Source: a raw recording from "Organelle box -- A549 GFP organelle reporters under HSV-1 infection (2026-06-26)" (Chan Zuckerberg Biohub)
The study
Live A549 human lung adenocarcinoma cells, each well carrying one GFP-tagged organelle marker, were left uninfected or infected with mCherry-tagged herpes simplex virus 1 (HSV-1) at MOI 3 and imaged on a spinning-disk confocal.

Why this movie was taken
It is one of 32 infected fields (wells B2, C2) for the chromatin marker H2BC21, with 9 uninfected fields (well A2) for comparison; it was not chosen for what it shows. This field is from infected well C2. Four panels of the same field: top left, GFP-H2BC21 (chromatin), a maximum projection that may not span the cells' whole depth; top right, label-free phase, one plane; bottom left, the virus's mCherry, which fills infected cells, one plane; bottom right, Hoechst (DNA), one plane. There are 7 frames, at 0, 3, 6, 9, 12, 15 and 18 h after virus was added; 0.352 µm per pixel. Contrast is fixed, gamma is 0.7 for fluorescence, and the brightest parts can saturate. Bleaching, drift and focus are uncorrected. Cells can move, divide or detach unseen between frames, and fields of one well may overlap.

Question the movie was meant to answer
Do the chromatin marker, DNA stain, cell shape and viral mCherry signal change over 18 h after virus is added, and if so, when and in which cells?

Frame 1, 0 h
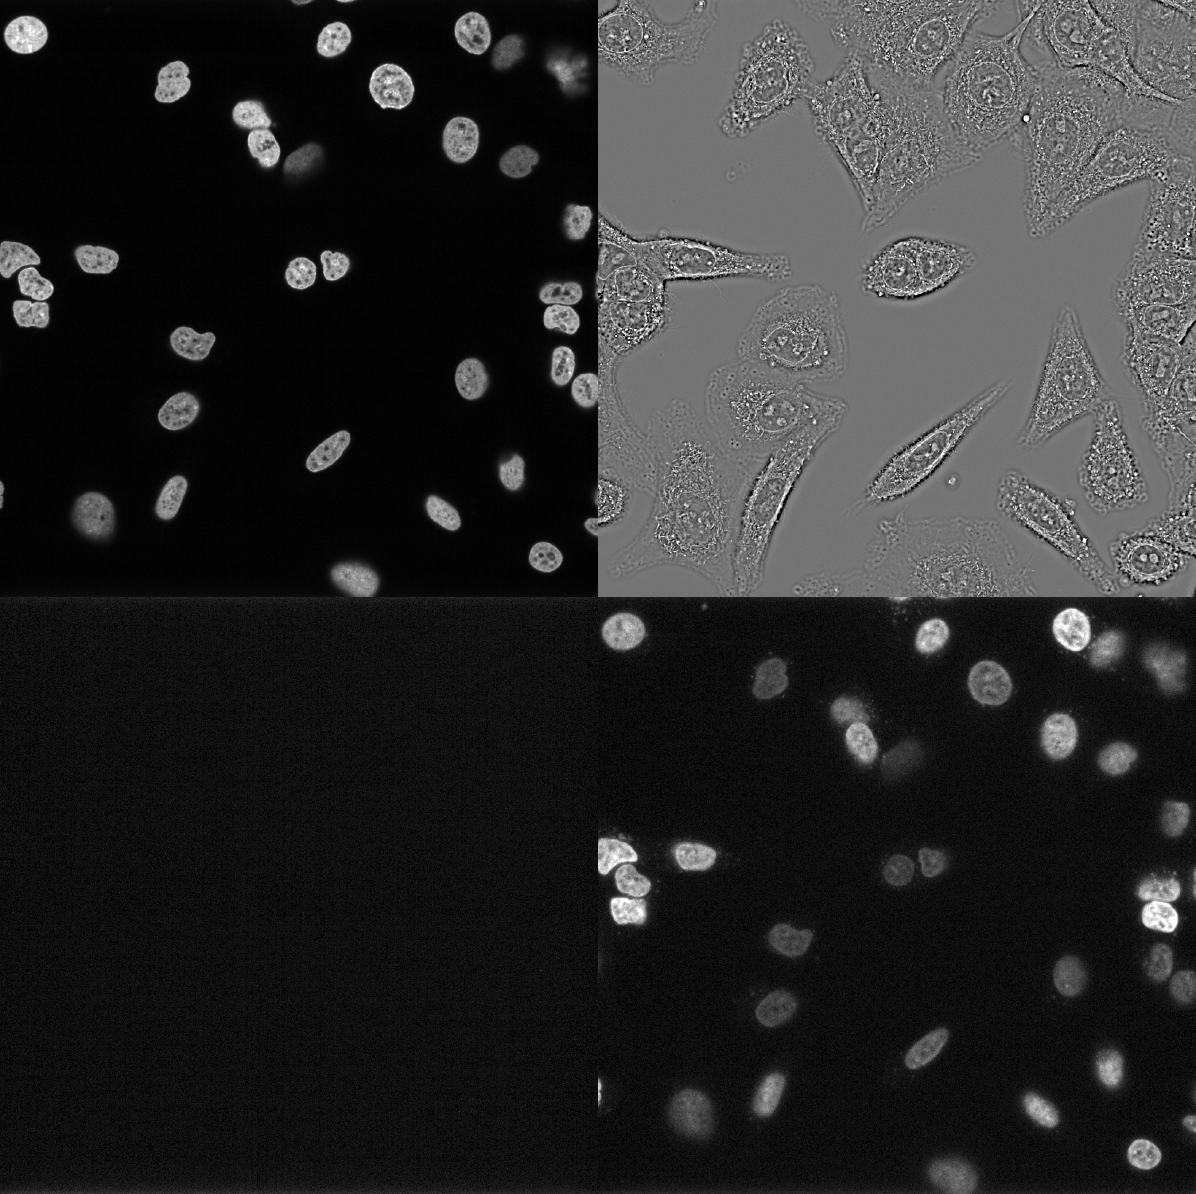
These A549 lung carcinoma cells are in interphase and still run their own gene programme. H2BC21 is a core histone, so its GFP tag marks DNA wrapped into nucleosomes, while Hoechst reports the DNA itself. In both, the nuclei are smooth ovals or slightly lobed, with mottled chromatin. The dark holes in the histone signal match the dense bodies inside nuclei in phase, as expected for histone-poor nucleoli. I see no clear mitotic figure. The cells are well attached, some broad and thin, others spindle-shaped or in tight groups. One isolated body near the middle holds two nuclei side by side; it could be a binucleate cell or two tightly joined cells, and this frame does not settle which.

HSV-1 is known to deliver its DNA through nuclear pores, borrow host RNA polymerase II and build replication compartments that push host chromatin toward the nuclear edge. Following histone and DNA together tests whether that happens here, and whether it accompanies rounding.

Viral mCherry is at background everywhere, which fits virus only just added: the reporter must be made by the infected cell, so its absence cannot show which cells virions have entered. At MOI 3, random uptake would leave about 5% of cells uninfected. Hoechst brightness already differs between nuclei, probably through DNA content, dye uptake and focal height, so each nucleus needs comparing with itself.

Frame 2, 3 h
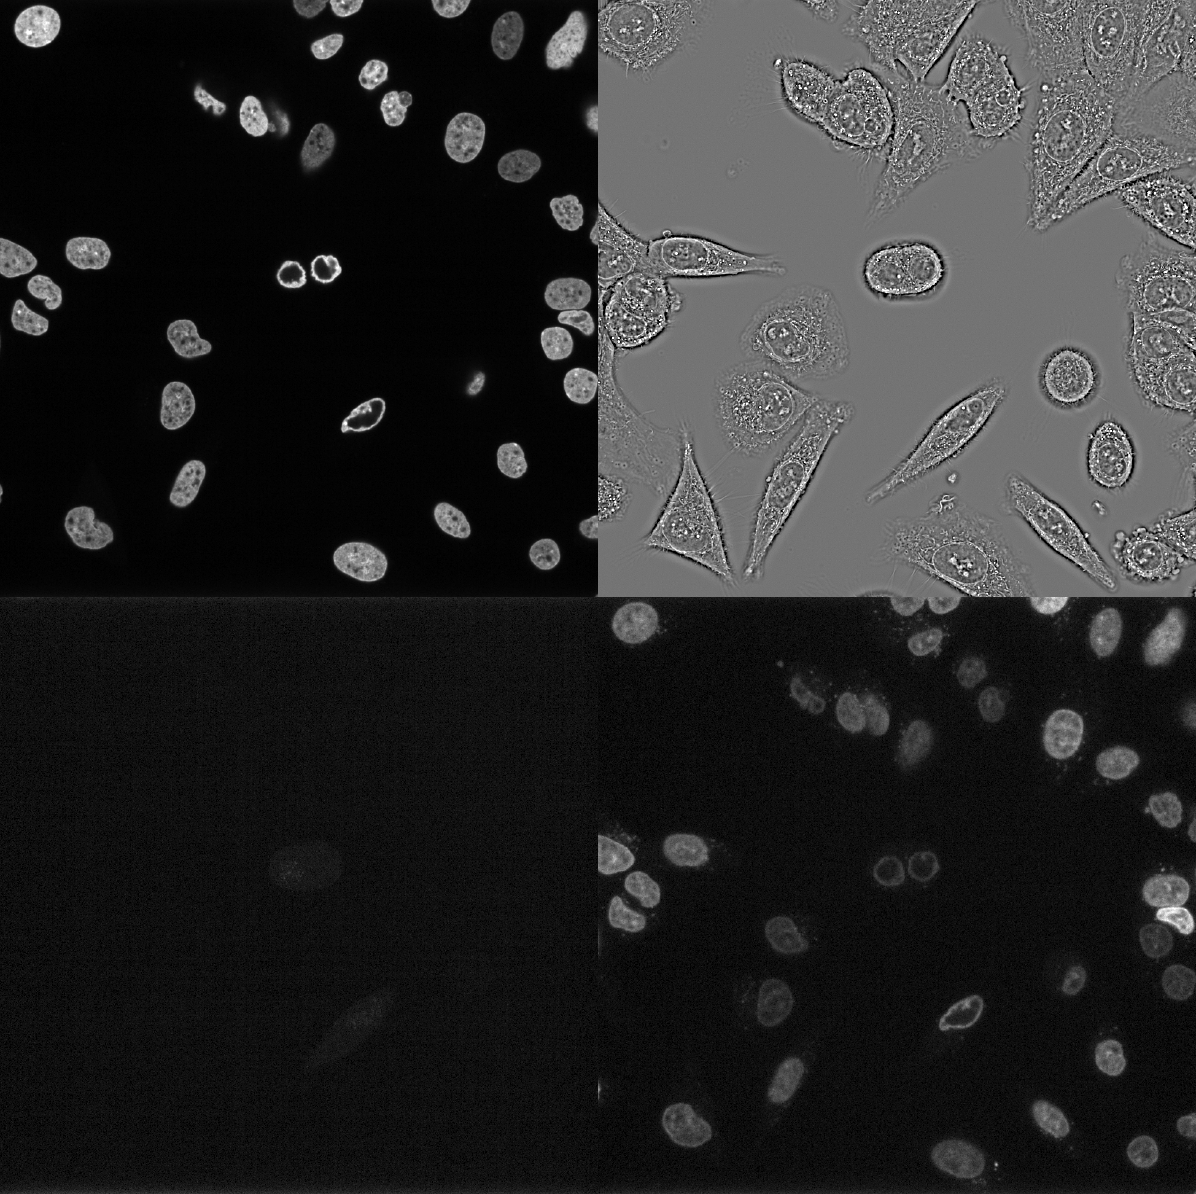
The virus has already taken over three nuclei: the two in the isolated central body and the one in the spindle-shaped cell below it. In all three, H2BC21 and Hoechst have left the interior for a thin, uneven rim, and viral mCherry is faint but clear. Because histone and DNA move together, host chromatin is being relocated rather than simply stripped of histone. Expanding replication compartments probably drive this; in Vero cells one enlarged compartment forms at about 4 h as chromatin moves to the edge (PMC6832731), but no viral DNA is labelled here. In the left central nucleus and the spindle cell, mCherry also forms fine puncta over the emptied nucleus, so some of the reporter gathers there.

The host can still divide. Near the top, one large nucleus has become two of about half its size, in a rounded, blebbing pair without clear mCherry; one carries a small dim body, probably a micronucleus.

Rounding follows a separate course. The central body has compacted, yet the spindle cell stays elongated. Two cells to its right have rounded: one, with a small compact chromatin mass, shows only a trace of mCherry, the other none.

Elsewhere chromatin remains mottled, so infection is unsynchronised, as in other cultures where onset varies by more than 3 h (PMC5671993). Hoechst dimmed in mCherry-negative nuclei too, and by about a quarter in uninfected fields, so bleaching or dye loss is likelier than DNA loss.

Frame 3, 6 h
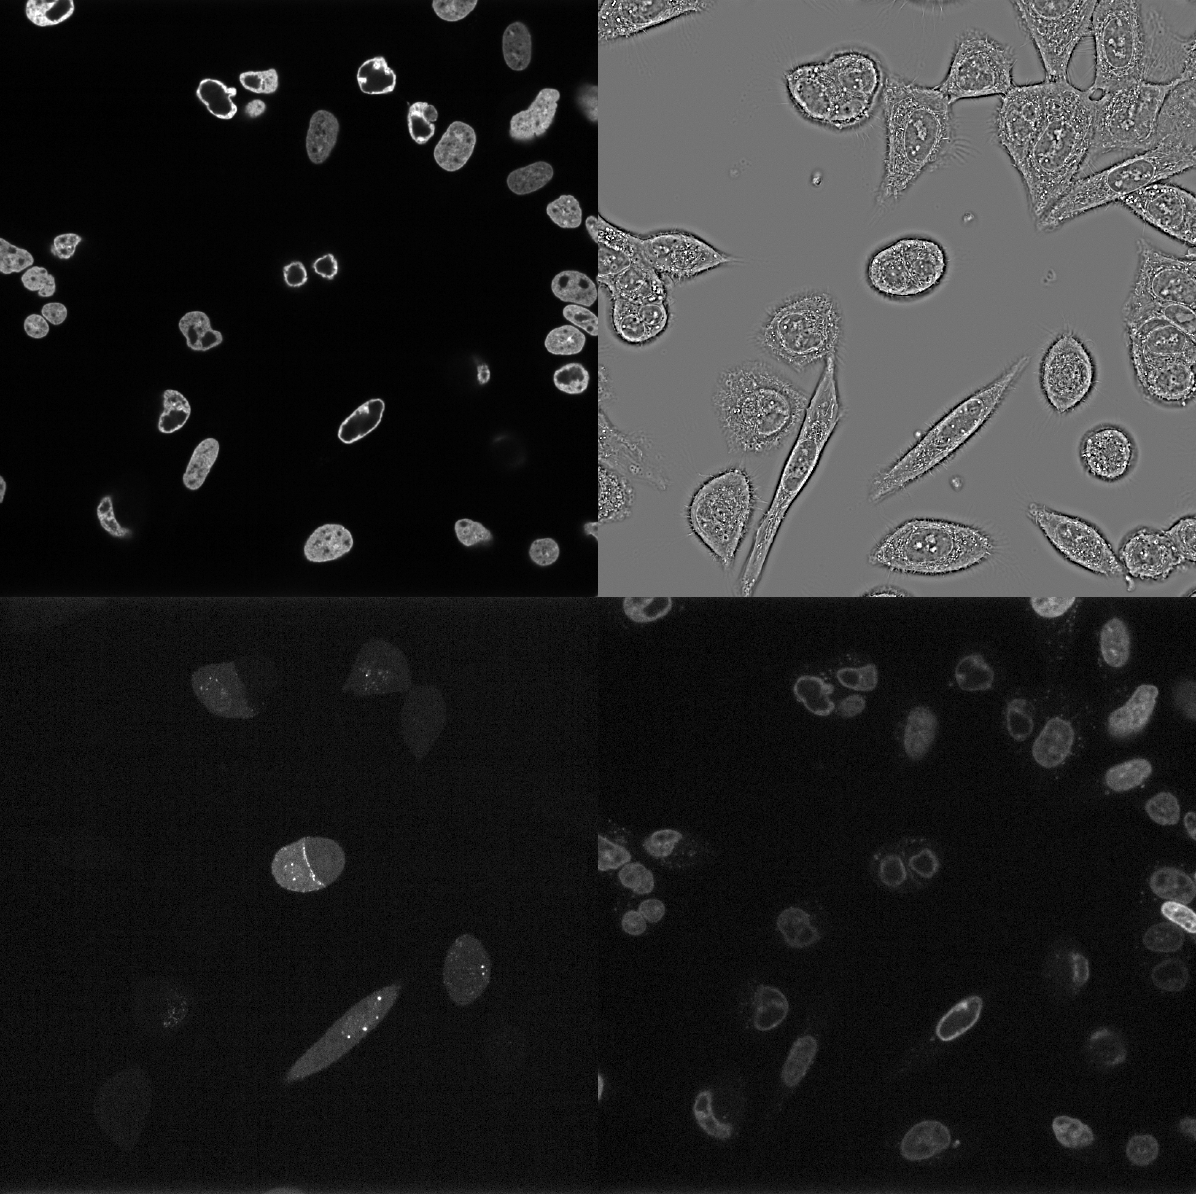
The virus is now clearing host chromatin in many more nuclei, and their different stages suggest a sequence. Some nuclei, including several at the right edge and in the flat cells at left, have one or two large voids in otherwise mottled H2BC21. Others have an emptied half or a crescent, and several near the top now have only rims. Replication compartments probably start at separate sites, then grow and merge. Hoechst largely shares these gaps, supporting displacement of chromatin. Partly cleared nuclei at the right edge lie in cells with no detectable mCherry, so reorganisation can precede visible reporter.

mCherry has risen in the earliest cells and appeared in several new ones. Its bright puncta lie mostly over clearing nuclei, as in the half-cleared flat cell at left, though their identity is unknown. The central body now shows a bright mCherry seam between unequally bright halves, so it is two tightly joined cells, perhaps sisters.

The two daughters of the recent division near the top are both mCherry-positive with emptying nuclei, so mitosis did not spare them. A faint H2BC21 thread links their nuclei, probably a chromatin bridge left from division.

The rounded cell with compact chromatin has gained clear mCherry and tapered again, showing that rounding can reverse.

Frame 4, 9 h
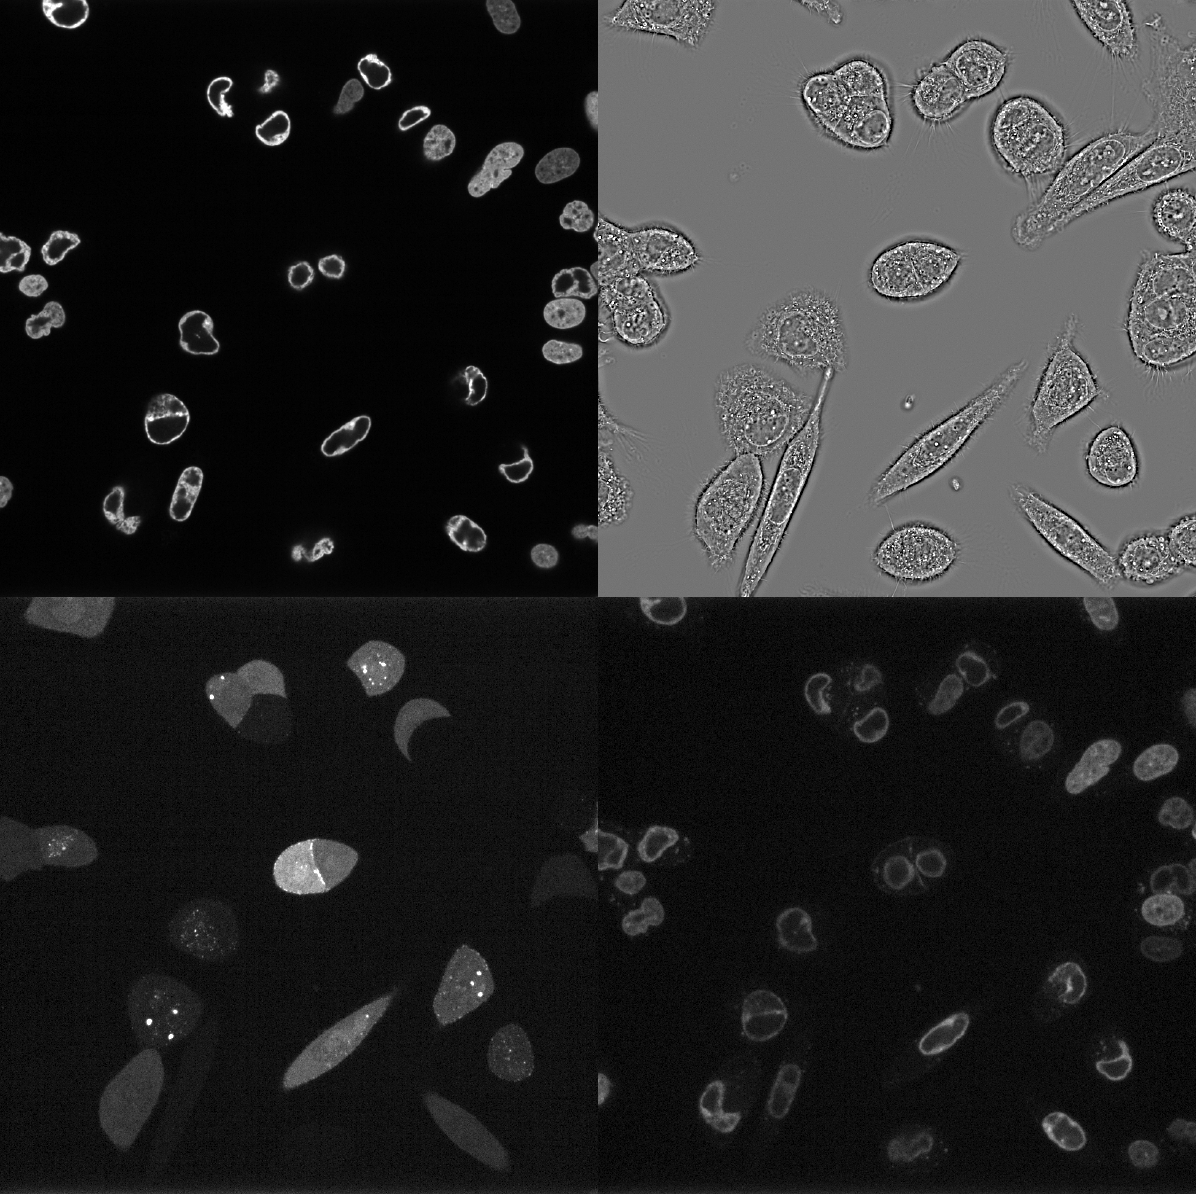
The virus is carrying chromatin clearing to completion in nuclei it had only started on at 6 h. The kidney-shaped nucleus in a flat cell at left had separate voids. It now has a thin H2BC21 rim around one cavity, as expected if replication compartments merge. Its neighbour below is halfway and has swollen, its outline growing by about 60%, with a straight band of chromatin between an empty half and a mottled one, probably compressed by the expanding compartment. Hoechst shows matching gaps.

The thin spindle cell beside them was mottled and mCherry-negative at 6 h and now has several voids together with faint mCherry. Both changes fell inside one interval, so their order in this cell is unknown. mCherry has spread to many cells, but stops sharply at borders: one positive cell curves around a negative neighbour.

The upper cells have pulled in and rounded, while both infected spindle cells at lower right stay elongated. One bottom-edge cell compacted as its intact nucleus became small, irregular lobes with little mCherry, perhaps from nuclear deformation or death. Several right-hand nuclei remain mottled, so some cells are late or uninfected.

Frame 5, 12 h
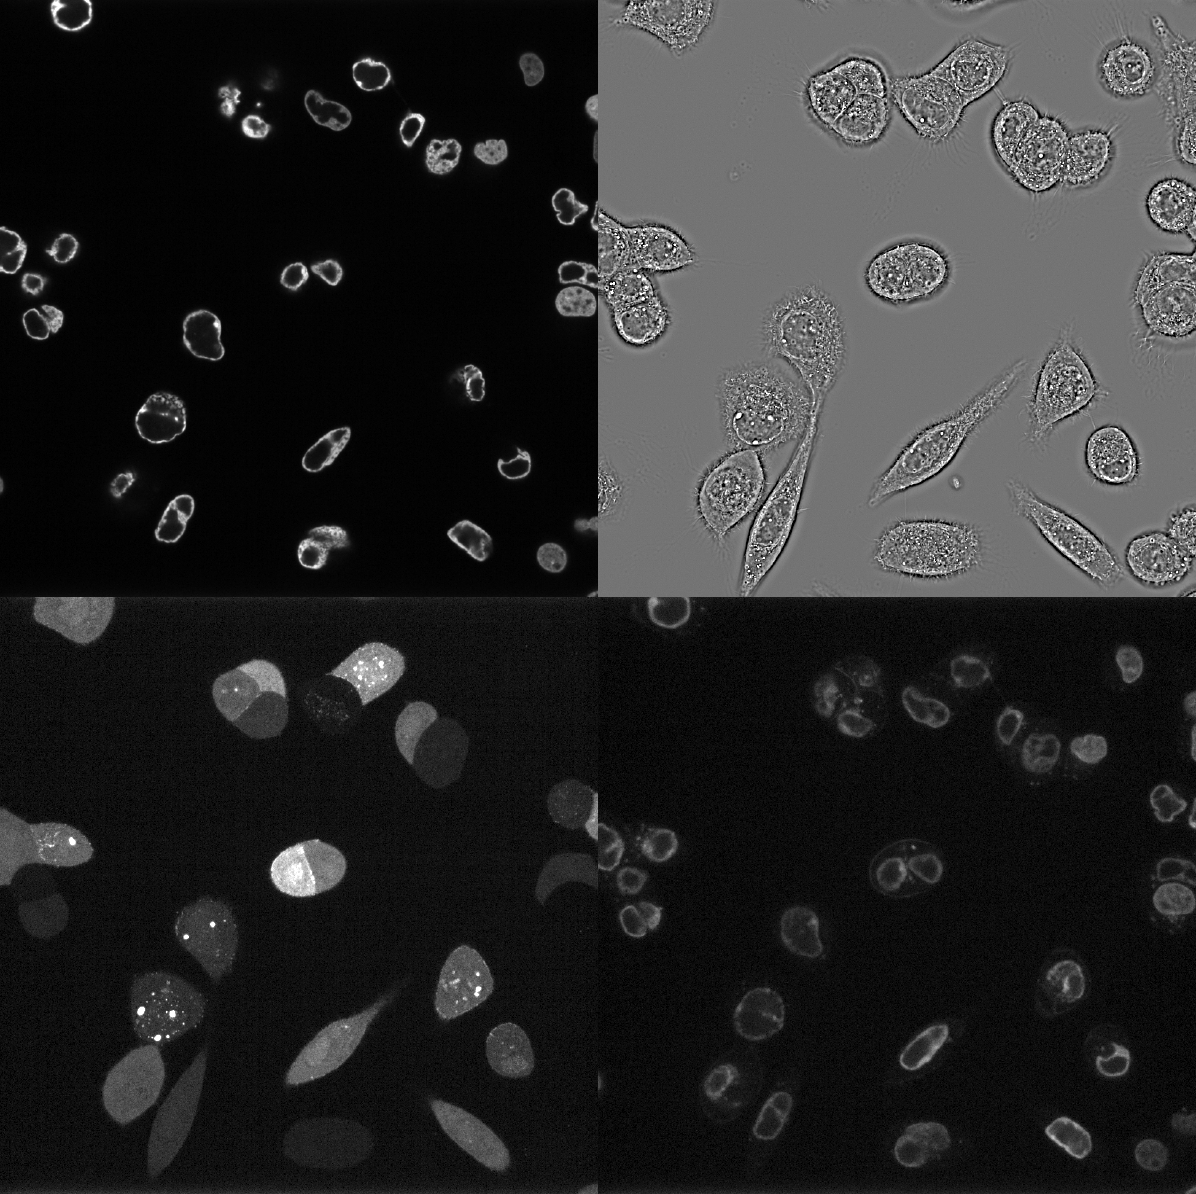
The virus is now advancing in the late cells, and the order matches earlier cells. In the thin spindle cell at left, several voids have become two large ones divided by a narrow bridge of H2BC21, and mCherry, barely detectable at 9 h, is now clear. The half-cleared nucleus beside it has swollen rounder and its chromatin band has broken up, as expected if replication compartments are joining. Nuclei still mottled at 9 h in the left group, near the top and at the right edge have emptied or begun to, with faint mCherry. The cell hugged by the crescent-shaped one is now weakly positive, from slow first infection or spread.

The bottom-edge cell has spread again, with a larger two-lobed nucleus and faint mCherry, so death at 9 h now looks wrong.

In the tight upper trio, nuclei look crumpled or dim, through collapse or leaving focus. The upper-right spindle cells have rounded without mCherry or obvious clearing, so rounding alone does not identify infection.

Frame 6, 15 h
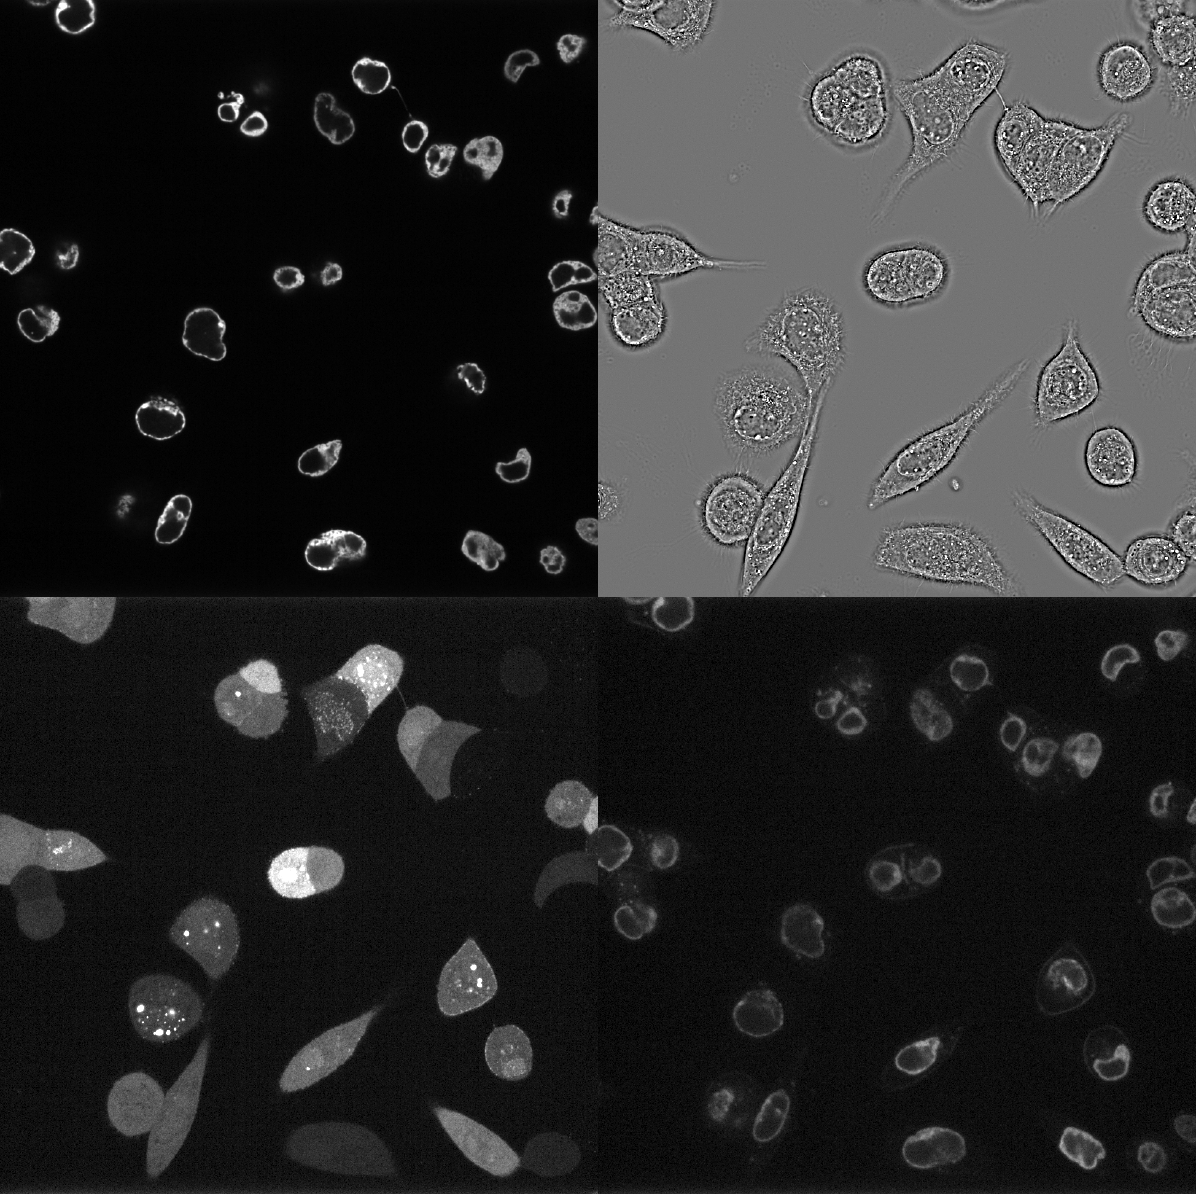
The virus is now reaching the last holdouts. The rounded upper-right cell, unmarked at 12 h, has pushed its chromatin into a crescent and gained faint mCherry, so here rounding came before visible infection. At lower right, another smooth nucleus has become small and riddled with voids, also with faint mCherry. The right-hand cell of the upper-right trio has re-spread, and its larger nucleus has voids with only just visible mCherry, so the order is unresolved there. At the right edge, however, the cell bordered by a positive crescent now has large voids in both H2BC21 and Hoechst with no mCherry above background, placing reorganisation first.

In the thin spindle cell the histone bridge has largely gone, and its half-cleared neighbour has one cavity capped by chromatin, supporting merging compartments.

In the two infected lower-right spindle cells, chromatin lies heaped at one end of one nucleus and seems to fill the other. Single-plane Hoechst shows the second is still hollow but notched, so folding rather than recovery explains it.

In the tight upper-left trio, one nucleus has broken into small pieces, and the two dimmer cells are now almost equal in mCherry across a faint border.

The H2BC21 thread between the two upper sister nuclei is now bright and runs along a thin intercellular strand, as expected for a persistent chromatin bridge.

